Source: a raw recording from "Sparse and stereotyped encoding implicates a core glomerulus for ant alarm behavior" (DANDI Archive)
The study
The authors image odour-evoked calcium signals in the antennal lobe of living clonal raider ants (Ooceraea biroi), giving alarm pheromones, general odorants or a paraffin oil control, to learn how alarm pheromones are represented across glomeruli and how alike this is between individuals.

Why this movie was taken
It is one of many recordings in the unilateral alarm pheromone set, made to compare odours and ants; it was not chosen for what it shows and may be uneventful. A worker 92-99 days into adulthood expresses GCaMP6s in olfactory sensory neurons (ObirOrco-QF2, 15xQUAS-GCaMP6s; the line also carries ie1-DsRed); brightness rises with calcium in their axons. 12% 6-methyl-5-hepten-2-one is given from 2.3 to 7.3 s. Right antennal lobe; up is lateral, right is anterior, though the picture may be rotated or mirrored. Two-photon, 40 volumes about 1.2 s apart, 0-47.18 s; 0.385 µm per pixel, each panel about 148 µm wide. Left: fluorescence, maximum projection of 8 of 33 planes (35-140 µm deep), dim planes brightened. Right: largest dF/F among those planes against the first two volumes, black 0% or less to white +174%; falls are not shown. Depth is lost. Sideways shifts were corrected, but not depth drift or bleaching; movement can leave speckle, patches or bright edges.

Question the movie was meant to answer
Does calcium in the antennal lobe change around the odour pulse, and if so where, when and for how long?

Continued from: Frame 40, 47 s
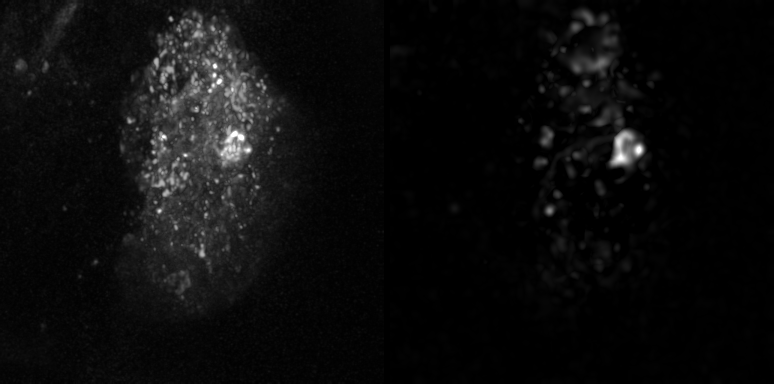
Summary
Odorant receptors with Orco drive spikes in antennal neurons, whose axons bring calcium signals into antennal lobe glomeruli. The axons are at rest through 4 s, apart from weak speckle. At 5-6 s dF/F rises in a lateral patch and an anterior cluster, but speckle spreads with it. At 7 s the speckle and lateral patch drop away while the anterior cluster, probably one glomerulus, remains. Its terminals then brighten steadily against the rest of the lobe, by about a fifth at 10 s, nearly half at 16 s and roughly 70% by 24 s, and stay near that level to 47 s.

The dF/F swings more than the terminals do: it is high at 19-28 s, then alternates. Depth shifts probably cause this, because speckle and the lateral patch swing in step. A ring of posterior terminals is visible at 0, 11 and 35 s but loses its outline at 24 and 47 s, when speckle spreads. Outside the lobe, posterior neurites brighten from 5-6 s, peak near 18 s and fade by about 39 s, without following those swings.

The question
Largely answered for one glomerulus. Calcium rises in one anterior glomerulus, distinguishable from movement 5-6 s after odour onset, builds for more than 10 s and lasts to the end, about 40 s after the pulse. The still volumes at 35-36 and 41-42 s are the best evidence: the glomerulus is 18-35% above baseline when almost nothing else is. The lateral patch is probably movement: it vanishes in still volumes, its terminals scarcely brighten, and in a second trial of this ant a matching patch is already present as the odour valve opens. That trial, and one in each of two other ants given this odour, also show a similarly placed glomerulus brightening slowly from about 7-10 s and staying bright, which makes odour the likely cause. No paraffin oil trial was compared, onset timing at the antenna is unknown, true amplitude cannot be read through the depth shifts, and weak responses elsewhere could be missed.

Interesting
1. The anterior glomerulus outlasts the pulse by some 40 s, far longer than GCaMP6s decay should allow. In the same ant, responses to 48% 4-methyl-3-hexanol had largely faded by the end, so the indicator can recover within this time. Fly receptor axons can also show calcium responses that outlast an odour by seconds (PMC5960692). Either 6-methyl-5-hepten-2-one lingers or its receptor neurons keep firing. I am confident the signal persists, unsure why. Antennal recordings, odour concentration measurements and oil trials would help.

2. Calcium within this glomerulus looks uneven, with a bright rim, dim core and anterior hot spot that separates as a knob at 41 s. Terminals may occupy a shell, as honeybee receptor axons do (PMC4148592), or the knob may belong to a neighbour. The pattern recurs, but depth could shape it. Motion-corrected single-plane imaging and glomerular staining could decide.

3. Beaded neurites posterior to the lobe brighten together, more than doubling from 16 to 17 s while the lobe is still, then fade as the glomerulus stays active. No such brightening appears in the second trial, so a link to the odour is unlikely. They could be neurons with separate timing, perhaps labelled through off-target expression, or tissue drifting slowly through the imaged depths. Confidence in activity is moderate. Tracing them, with DsRed as a possible movement reference if they express it, would test this.

